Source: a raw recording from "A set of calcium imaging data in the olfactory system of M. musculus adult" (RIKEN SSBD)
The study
Two-photon GCaMP imaging in living adult mice, covering sensory neurons, their axon terminals in olfactory bulb glomeruli, and mitral/tufted cells. The collection was made to compare activity during nasal airflow (natural breathing, artificial sniffing or continuous flow) and during odors at several dilutions.

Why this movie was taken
It is one of a benzaldehyde/valeraldehyde series under periodic or continuous airflow, here benzaldehyde 1:100 with continuous airflow replacing sniff pulses (odor, dilution and airflow inferred from file labels; the odor itself may be pulsed). It films mitral/tufted cells, inferred to be dendrites in glomeruli; the GCaMP variant is not recorded. Both panels show the same 509 x 24 µm strip. Top, gray: fluorescence, fixed contrast, lightly smoothed. Bottom: dF/F against the mean of 39-44 s, 4 µm blur: black no change, red +30%, yellow +80%, white +150% or more, blue -25%, cyan -50%. There are 395 frames, 0.106 s apart, each the mean of 3 scans, from 39.0 to 80.8 s of an 81 s recording. Stimulus times are unknown. Motion and bleaching are uncorrected, detector offset is not subtracted, and the narrow strip shows little of the surroundings. It was not chosen for its content and may be uneventful.

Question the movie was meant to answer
Does fluorescence in this strip change during the recording, and if so where, when and in which direction?

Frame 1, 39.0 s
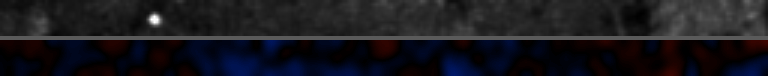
Mitral and tufted cells carry the olfactory bulb's output. Each typically sends an apical dendrite into one glomerulus, where its tuft receives glutamate from sensory axons expressing a single odorant receptor, while periglomerular and short-axon cells restrain it. Calcium enters the tuft through voltage-gated channels and NMDA receptors, so GCaMP follows depolarization and firing, smoothed over several hundred milliseconds. Other work shows that sniffing paces this input, and that airflow alone can drive some sensory neurons mechanically. Continuous flow removes the imposed sniff pulses, so the test is whether benzaldehyde then excites, suppresses or leaves these dendrites unaffected.

At this moment the dendrites appear to be near rest. GCaMP is dim and diffuse along most of the strip, as expected of fine, intermingled processes, and brighter at one end beyond a dark gap that may be a vessel or a border between glomeruli. One compact, very bright spot could be a GCaMP-filled process in cross-section, a small unhealthy cell or autofluorescent material; brightness alone does not mean activity. Departures from baseline are weak, patchy and of both signs, with no whole glomerulus changing together. This frame lies within the reference period, so such scatter is probably mostly noise, and "rest" here is relative to ongoing activity.

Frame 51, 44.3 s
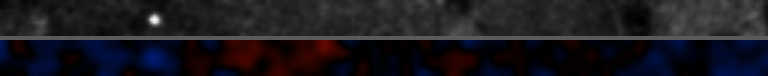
The dendrites show no sustained response yet; their calcium fluctuates weakly around the reference level. GCaMP in the dim stretch beyond the compact bright spot rises briefly by some 5-10% at about 40.8 s and 42.1 s, and slightly again now. Because the 42.1 s rise spans roughly 80 µm with fairly definite edges, my earlier reading of mostly noise was too simple: tufts sharing one glomerulus are probably receiving common spontaneous or breathing-related input. At 40.8 s the brighter end also rose, but it does not share the present increase.

A small structure beside the dark notch brightens twice, at 41.2 and 42.7 s, each time for a few tenths of a second and by some 20-30%, then dips below baseline at 43.5 s. The compact bright spot does not shift during either flash and the dark gap keeps its shape, so brief calcium events in one process or juxtaglomerular cell are likelier than tissue movement, although a slight local focus change is not excluded. Nothing here can be assigned to benzaldehyde.

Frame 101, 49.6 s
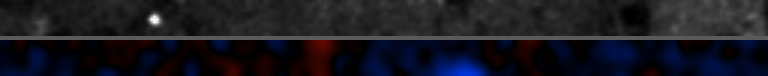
The dendrites still show no sustained response: calcium drifts up and down by well under 30%, and neither compartment holds a change. GCaMP in the brighter end rises by about 5% at 44.7-45.2 s, falls to some 6% low at 47.5-48.6 s and ends slightly low. The dim stretch beyond the compact bright spot loses its earlier rise by 45 s and stays at baseline apart from a small blip at 46.4 s. The two regions follow no consistent relation, since they rose together earlier and oppose each other only weakly now. Separate glomeruli with independent ongoing input would explain that, and the swings give no evidence of inhibition between them.

The small structure beside the dark notch stands out slightly at 48.5-48.8 s, then falls roughly 15-20% below baseline at 49.6 s as its outline fades. The compact bright spot does not shift with it, so lower ongoing activity in one process is as plausible as a local change of focus. No odor effect can be assigned.

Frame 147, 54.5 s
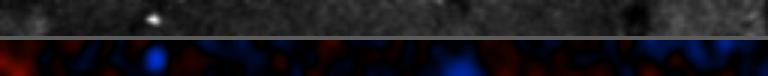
The dendrites still hold no sustained response, and the sharpest change now is probably the tissue moving rather than calcium. The compact bright spot stays round and close to baseline until 53.6 s, then at 54.5 s it loses up to about 20% of its signal and flattens for one frame. A fall in calcium would dim GCaMP without reshaping the structure, so a brief displacement, perhaps from a breath or a twitch, fits better. At the same moment the structure beside the dark notch dips about 10% and the far end beyond the bright spot rises by some 10-15%. Tissue sliding or tilting could cause all three, although a local calcium rise at that end remains possible.

Before this, the tufts in the dim stretch fire one brief event of their own: at 52.5 s their GCaMP rises by about 10% over the same territory, with the same edges, as at 42.1 s, then is gone within 0.2 s. That strengthens the case that they share one glomerulus and its spontaneous input. The brighter end sits about 5% low, lowest near 52.6 s, which could be weaker ongoing input, mild bleaching or focus drift. None of this is a convincing benzaldehyde effect.

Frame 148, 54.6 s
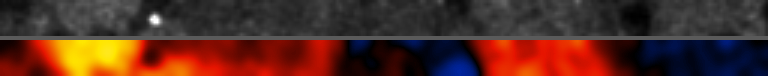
The dendrites now show their first strong response: calcium rises abruptly in separate territories within about a tenth of a second. GCaMP climbs by about 70-75% in a patch some 60 µm wide next to the compact bright spot on its far-end side, by roughly 15-30% across the spot's other side and by about 30% in a second patch before the dark gap. The stretch between stays near baseline, and the brighter end is slightly low. Such glomerulus-sized patches fit tufts receiving synchronous sensory input, probably followed by dendritic spiking. My two-compartment reading was too coarse; the dim region holds several units.

Movement alone explains this poorly, since the bright spot is round again, supporting a brief shift at 54.5 s. Other trials of this series begin their response within half a second of the same recording time, and a repeat of this one at the same frame, so the onset is locked to the stimulus program and a chance breath is unlikely. Benzaldehyde arrival is the best candidate, though a flow change at the valve could contribute, and one frame cannot show whether the response lasts.

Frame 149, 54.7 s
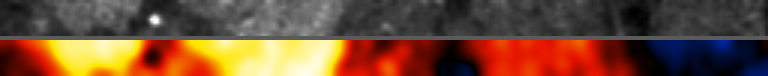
The response deepens and recruits a second strong unit, so the dendrites are being driven glomerulus by glomerulus. Across roughly 100 µm on the near side of the compact bright spot, GCaMP jumps in about 0.1 s from some 20% to well over 100% above baseline, overtaking the far-end patch, which led and now reaches about 100%. This staggered climb probably reflects differences in sensory drive or local inhibition, though one-frame timing cannot separate later onset from a steeper rise.

The larger patch ends abruptly, falling within about 10 µm to a neighbour only some 20-40% up. That suggests a glomerular border, with tufts on either side receiving different receptor input. The neighbour's new weak rise could be its own response or out-of-focus light. The patch before the dark gap holds its moderate rise, while the brighter end stays slightly low, too weakly to call inhibition. Because the bright spot is round and nearly unchanged, movement is now unlikely; benzaldehyde remains likely but unproven.

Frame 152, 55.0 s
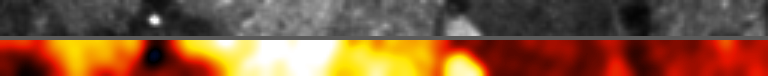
The dendrites are responding in sequence rather than as one block: early units pass their peak while new ones join. GCaMP in the far-end patch, which led, slips to about 60-80% above baseline, and the moderate patch before the dark gap halves. The large patch exceeds 150% at 54.8-54.9 s and just begins to fall. Its neighbour across the border climbs to about 80% only at 54.9-55.0 s, so this is its own response, not out-of-focus light as I allowed. Different sensory drive or local inhibition could stagger these peaks; the early declines probably mean waning drive or feedback inhibition.

The structure beside the dark notch goes from slightly low to well over 100% in about 0.3 s, sharp-edged, perhaps a tufted cell body. With the compact spot still round and only slightly dim, calcium entry fits best, so my movement reading of its earlier dips may have missed real activity. The brighter end turns positive, by about 20%, weakening any case for inhibition there. Sustained drive remains untested.

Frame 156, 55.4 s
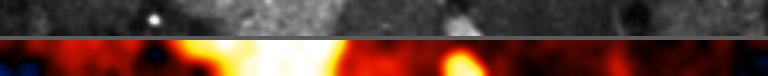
The dendrites now separate by how they are driven: one glomerulus-sized unit fires a second burst while the others shut down. GCaMP in the large patch drops from above 150% to roughly 60% by 55.2 s, then climbs back to nearly 150% by 55.4 s. Its neighbour, the far-end patch and the brighter end fall without rebounding so far, to about 20-30%, 20% and near baseline. With the compact bright spot still round, movement cannot easily explain so selective a recovery, and it confirms the border between the two units.

The large unit is probably re-excited by a fresh volley of sensory input, about 0.6 s after the first. That is the interval of the artificial sniffs in other trials of this series, and a repeat of this trial fires its second burst at the same moment, so a pulse of odor is likelier than a breath or an internal rhythm, although two peaks alone do not establish a rhythm. Weaker input or stronger inhibition may keep the others down.

The structure beside the dark notch stays above 100% throughout, suggesting continued firing or slow calcium clearance. The large patch's quick fall shows that GCaMP can follow calcium here faster than I first assumed.

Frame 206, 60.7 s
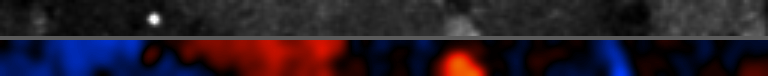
The dendrites are driven by a regular train of volleys, which ends just before this frame, while one patch is probably suppressed throughout. GCaMP in the large glomerulus-sized unit peaks eight more times after 55.4 s, about every 0.6 s, the peaks declining from about 135% above baseline to 80% and the troughs from 60% to 30%. The last peak comes at 60.4 s; no other follows, and the signal falls to about 20% now. A repeat of this trial peaks at nearly the same recording times, so delivery of odor in pulses, even under continuous airflow, probably sets this rhythm rather than breathing. The shrinking peaks fit adapting input or growing inhibition.

The neighbour across the border follows the same beat with peaks of 10-20%, returning nearly to baseline between them. The structure beside the dark notch follows it too, between about 95% and 35%. Shared timing therefore reports a common stimulus, not a common receptor.

The far-end patch, first to fire, crosses baseline at 56 s, sits 10-15% low by 57 s and barely responds to later pulses. Valeraldehyde makes the same patch fire at every pulse in other trials, so this is an odor-specific loss of response, by inhibition from driven glomeruli or failing sensory input, rather than focus drift. In other work, stronger excitation of mitral/tufted glomeruli accompanies stronger suppression in a subset (PMC11908152). A thin process by the dark gap also pulses at first, then dims from about 57.5 s, in all the benzaldehyde trials compared and not with valeraldehyde, so suppression is likelier than movement.

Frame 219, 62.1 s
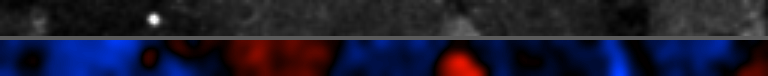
The pulsed drive has stopped, and the dendrites settle into a weak after-response. GCaMP in the large unit falls to about 5% above baseline at 60.9-61.3 s, returns to roughly 20% at 61.6 s and slips back to about 10% now, without resuming the 0.6 s train. The train lasted about 6 s, and other trials of the series end theirs within half a second of the same recording time, so withdrawal of the odor pulses is likelier than adaptation alone. The small rebound could be residual sensory input or release from inhibition.

The structure beside the dark notch holds near 45% through the large unit's trough, then sinks to about 25-30% while that unit recovers. Separate drive or slower calcium clearance would fit.

The neighbour across the border now sits 5-10% low, and the brighter end follows from 61.5 s, while the far-end patch stays about 15% low. Lateral inhibition or reduced tonic input could spread this way, but the smaller shifts could also be bleaching or focus drift, despite the steady compact spot.

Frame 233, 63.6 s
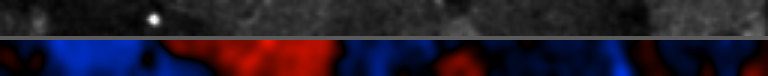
The large unit's dendrites regain a little activity after the pulses have ended. GCaMP there climbs from about 10% above baseline to some 15% by 62.3 s, then drifts unevenly to about 20% now. This slow, small rise contrasts with the earlier abrupt volleys and suggests weak continuing drive, or gradual release from inhibition or adaptation, rather than new synchronized input. The elevated area also extends as an oblique wedge toward the compact bright spot, probably where the strip cuts the glomerulus's edge.

The structure beside the dark notch behaves differently: it reaches about 45% at 62.3 s, falls back to about 30%, rises briefly at 63.3 s and drops to some 15% now, just as the large unit is highest. That further favours separate drive, though slight movement could add to such quick swings.

The far-end patch stays about 15% low beside a steady compact spot, consistent with lasting suppression. The brighter end returns close to baseline, so its earlier dip was not a lasting spread of inhibition.

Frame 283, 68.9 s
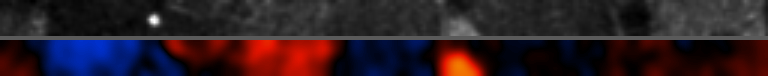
The large unit's dendrites remain modestly active about 14 s after the first burst, with no clear further recovery. GCaMP there falls from about 22% above baseline at 64.5 s to about 15% at 65.4 s, climbs to about 30% at 67.1 s and settles near 20-25%. Weak, fluctuating sensory drive or persistent network activity would fit; after so long, slow calcium clearance alone would not. Whether benzaldehyde lingers in the nose is unknown.

The structure beside the dark notch swings between about 10% and 45%, rising while the large unit dips at 65.4 s but high with it at 67.1 s. Separate drive remains likely, although its outline is crisper when bright, so small focus shifts may contribute.

The far-end patch stays about 15% low, within nearly fixed borders and beside a steady compact spot. That favours lasting local inhibition or lost tonic input over uniform bleaching. The thin process by the dark gap climbs back to baseline by about 65.5 s and then slightly above it. Other benzaldehyde trials repeat this slow dip and recovery, and valeraldehyde trials do not, so it is better read as reversible suppression than as movement. The brighter end turns only weakly positive.

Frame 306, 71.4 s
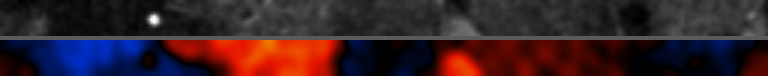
Two dendritic territories gain calcium together late in this interval, after more than a second of steady activity. GCaMP in the large unit holds near 20-25% above baseline until 70.7 s, then reaches about 35-40% by 70.9 s and stays there at 71.4 s, strengthening the wedge toward the compact bright spot as well. The neighbour across the border remains slightly low and the spot unchanged, so a selective increase in sensory drive, or a partial release from inhibition, fits better than movement. The rise is much smaller than the first bursts, and nothing ties it to a new odor pulse.

The territory before the dark gap begins its own recruitment: from just below baseline at 70.6 s it climbs steadily to about 10% above by 71.4 s. This is small, but it is uniform across the whole territory and about ten times that territory's scatter before the odor, so it is a real, slow re-excitation. The steady ramp suggests gradually growing drive or fading inhibition rather than a volley.

The structure beside the dark notch falls from about 45% to 20-30%, recovers to about 40% at 70.2 s and dips below 20% at 71.0 s as the large unit rises, again favouring separate drive. The far-end patch stays about 15% low, so whatever re-excites the large unit does not relieve its probable suppression.

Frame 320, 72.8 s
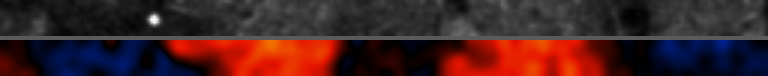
The dendrites in the territory before the dark gap, already drifting up, now fire in synchrony for the first time since the opening response. Their GCaMP sits at about 10-15% above baseline until 72.6 s, then reaches roughly 30-40% across some 80-90 µm by 72.8 s. The rise stops near the gap, while the brighter end beyond slips from slightly positive to 5% low and the compact spot stays steady. Movement explains this poorly. A repeat of this trial bursts at the same moment, and in the periodic trials of this series the airflow-locked modulation of calcium stops at about this time, so a change of nasal airflow is the best candidate for a synchronous volley; a chance breath is unlikely.

The large unit's tufts sag to about 25% at 71.9 s and regain about 35% by 72.6 s, before this jump, so the two units are not simply locked together. The structure beside the dark notch falls from about 40% to near 10% by 72.6 s, its outline softening, then partly recovers with the burst; focus may contribute.

The far-end patch, about 15% low until now, recovers to nearer 6% low at 72.8 s. The repeat shows the same blip, so it probably shares the event.

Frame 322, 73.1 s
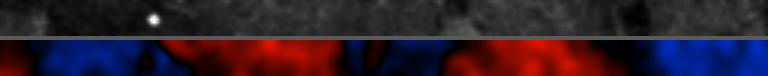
The burst in the territory before the dark gap is brief: its dendrites lose much of their calcium within about 0.2 s. GCaMP there falls from 30-40% above baseline to about 26% at 72.9 s and 20% now, only a little above its level before the jump. The large unit's tufts decline alongside it, from about 35% to 15-20%. A short volley that ends or is cut off by feedback inhibition would explain this better than renewed steady drive. The shared fall suggests a common input, such as a change of airflow, although the large unit had begun rising earlier.

Beyond the gap, the brighter end drops from 5% to about 15% low in 0.2 s, its clearest negative shift so far. All the other trials compared, with either odor, show this fall at nearly the same recording time, whether or not the neighbouring territory bursts. Loss of tonic input that airflow had sustained is therefore likelier than lateral inhibition by the burst. The far-end patch slips back to about 10% low, so its recovery was transient. Nearly every territory falls together, but the compact spot stays round and steady, so slight defocus is at most a contributor.

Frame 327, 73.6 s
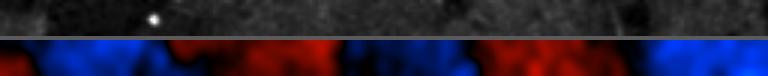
The brighter end's dendrites keep losing calcium after the neighbouring burst has ended. GCaMP there sinks from about 15% to 20% below baseline by 73.4 s and stays low across the whole area. Lost tonic input fits this uniform fall best, since the tufts just across the dark gap do not share it; in other work, blocking nasal airflow lowers the resting calcium of glomeruli (PMC13116878). The neighbours' decline stops, and they hover around 15-20% above baseline, so the burst leaves some residual activity rather than simply shutting off. The large unit's tufts drift down to about 13-15%, and the far-end patch slips back to about 15% low.

The structure beside the dark notch drops from about 15% above baseline to 10-15% below, its first clear negative value since the opening response. Its outline disappears while the thin process by the gap becomes crisper, so a small tilt through focus may contribute. Loss of the same airflow-dependent drive is as plausible, so I would not call this inhibition. The steady compact spot argues against a large shift.

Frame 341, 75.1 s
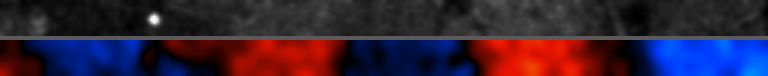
The dendrites in the territory before the dark gap are active again, and this time the activity lasts. GCaMP there eases to about 12% above baseline at 74.1 s, climbs to 25% by 74.5 s and holds 25-30%, more in places, now, whereas the 72.8 s burst faded within 0.2 s. This continues the slow build-up that began near 71 s, interrupted by the burst. Renewed drive or relief from inhibition is likely; my reading of only a short volley was too narrow.

The large unit's tufts do not follow: after a brief rise to about 25% at 73.8-73.9 s, they fall to 5-10% by 74.6-74.9 s while the other territory climbs, then regain about 20%. This opposition weakens a single shared input, and mutual inhibition is possible.

The brighter end deepens slowly from 20% to about 25% low whether its neighbour falls or rises, so moment-to-moment inhibition by that neighbour is unlikely and lost tonic input remains the better reading. The structure beside the dark notch turns positive as its outline appears at 74.5 s and dips as it fades, so focus may contribute. The far-end patch remains about 13-15% low.

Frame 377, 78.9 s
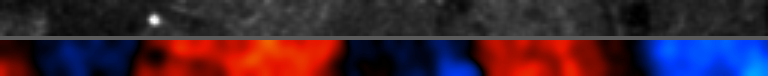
The two driven units change independently, the large unit's dendrites ending more active and those before the dark gap less so. GCaMP in the large unit jumps above 30% at 75.1-75.3 s, dips to about 10% above baseline at 75.7 s, recovers to nearly 30% by 76.3 s, and then fluctuates between about 15% and 35%, near the top of that range now. The territory before the gap reaches about 33% at 75.6 s, holds a plateau near 30% until 77.5 s, whatever the large unit does, and sinks to about 22% by the end. This plateau gives no support to mutual inhibition; independently fluctuating drive explains it better.

Activity also spreads up to and around the compact bright spot: the wedge beside it climbs slowly from about 5% to more than 20%, while the spot stays steady. Fine oblique processes beside the spot become clearer from 76.3 s, so a small focus change may exaggerate this spread. The structure beside the dark notch goes from weakly positive to about 15% low as its outline fades, which could be focus or lost drive.

The far-end patch eases to about 6% low, while the brighter end stays about 25% low, unaffected by either unit's swings.

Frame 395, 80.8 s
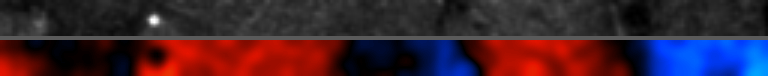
The dendrites end the recording in a divided state: two units remain active about 26 s after the first burst, while the brighter end stays about 25% below baseline. GCaMP in the large unit swings between about 20% and 35% above baseline, high near 79.2, 79.8 and 80.6 s and lower between, without a net trend. These peaks are unevenly spaced and far smaller than the regular 0.6 s volleys of the opening response, so irregular residual drive or network activity fits better than a continued rhythm. The territory before the dark gap holds near 20%, without consistently opposing the large unit.

The far-end patch eases from about 6% low to baseline by 80.0 s and ends there. Its suppression, which I called lasting, is therefore slowly reversible, as expected if inhibition wanes or tonic input returns; bleaching would not reverse. The steady compact spot argues against a large focus shift. The structure beside the dark notch stays some 15-20% low. Whether benzaldehyde is still present remains unknown.

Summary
Mitral and tufted cell dendrites receive sensory input within glomeruli, where local interneurons restrain them; GCaMP reports the resulting calcium. From 39 to 54.5 s these dendrites only fluctuated weakly, with brief 5-10% events confined to the later large unit. At 54.6 s calcium rose abruptly in the far-end patch, and at 54.7 s in the large unit beside the compact bright spot; the patch reached about 100% and the unit about 150%. The large unit's neighbour and the structure beside the dark notch peaked slightly later. The large unit then fired ten volleys at 0.6 s intervals, the last at 60.4 s, its peaks declining to 80%; the neighbour and notch structure followed the same beat. After the train it fell to about 5%, then fluctuated around 10-40% to the end. The far-end patch fired once, fell 10-15% below baseline by 57 s and recovered by 80 s. The territory before the dark gap was slowly recruited from about 71 s, burst briefly at 72.8 s and stayed 10-35% up. The brighter end dropped sharply at 72.8-73.3 s and ended about 25% below baseline. Pulsed sensory drive shaped by inhibition, followed by loss of airflow-dependent input, would explain this mosaic, but input, inhibition and airflow were not measured here.

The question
Yes, fluorescence changes, and the movie answers where, when and in which direction clearly for the main response and the brighter end's fall, partly for the weaker changes. The 39.0 s frame shows only weak, mixed departures. At 54.7 s the large unit and far-end patch are strongly up, the territory before the dark gap moderately up and the brighter end slightly low. By 62.1 s the far-end patch is below baseline, the large unit weakly positive. The 73.1 and 80.8 s frames show two units up and the brighter end down. Other trials of the series begin and end the pulsed response, and drop the brighter end, within half a second of the same recording times, so these events follow the stimulus program. The far-end patch's single firing and later dip occur in the benzaldehyde trials compared and not with valeraldehyde under continuous flow, which ties them to the odor. The notch structure's late swings and shifts of a few percent may include focus or bleaching. Stimulus times are still inferred, and no odor-free trial was available.

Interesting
First, the large unit fired ten times at 0.6 s intervals although airflow was labelled continuous. A repeat peaks at nearly the same recording times, so pulsed odor delivery is likelier than breathing. The train is certain, its source is not. Logging the odor valve, nasal pressure and respiration would test it.

Second, the far-end patch led the response, then stayed below baseline for over 20 s before recovering, yet valeraldehyde makes it fire at every pulse. Inhibition from other glomeruli or failing sensory input could cause this; I am confident of the reversible, odor-specific fall, but not its cause. Imaging sensory terminals alongside the dendrites, and blocking GABA receptors locally, would separate them.

Third, the brighter end lost about a quarter of its signal when, in periodic trials, the airflow-locked modulation stops. Steady airflow may have kept these dendrites tonically active; nasal airflow does support resting glomerular activity in other work (PMC13116878). The fall is repeatable, its cause inferred. Switching clean air on and off, without odor, would test it. The territory before the gap, recruited from about 71 s, shows no consistent opposition to the large unit, so mutual inhibition between them remains speculative.

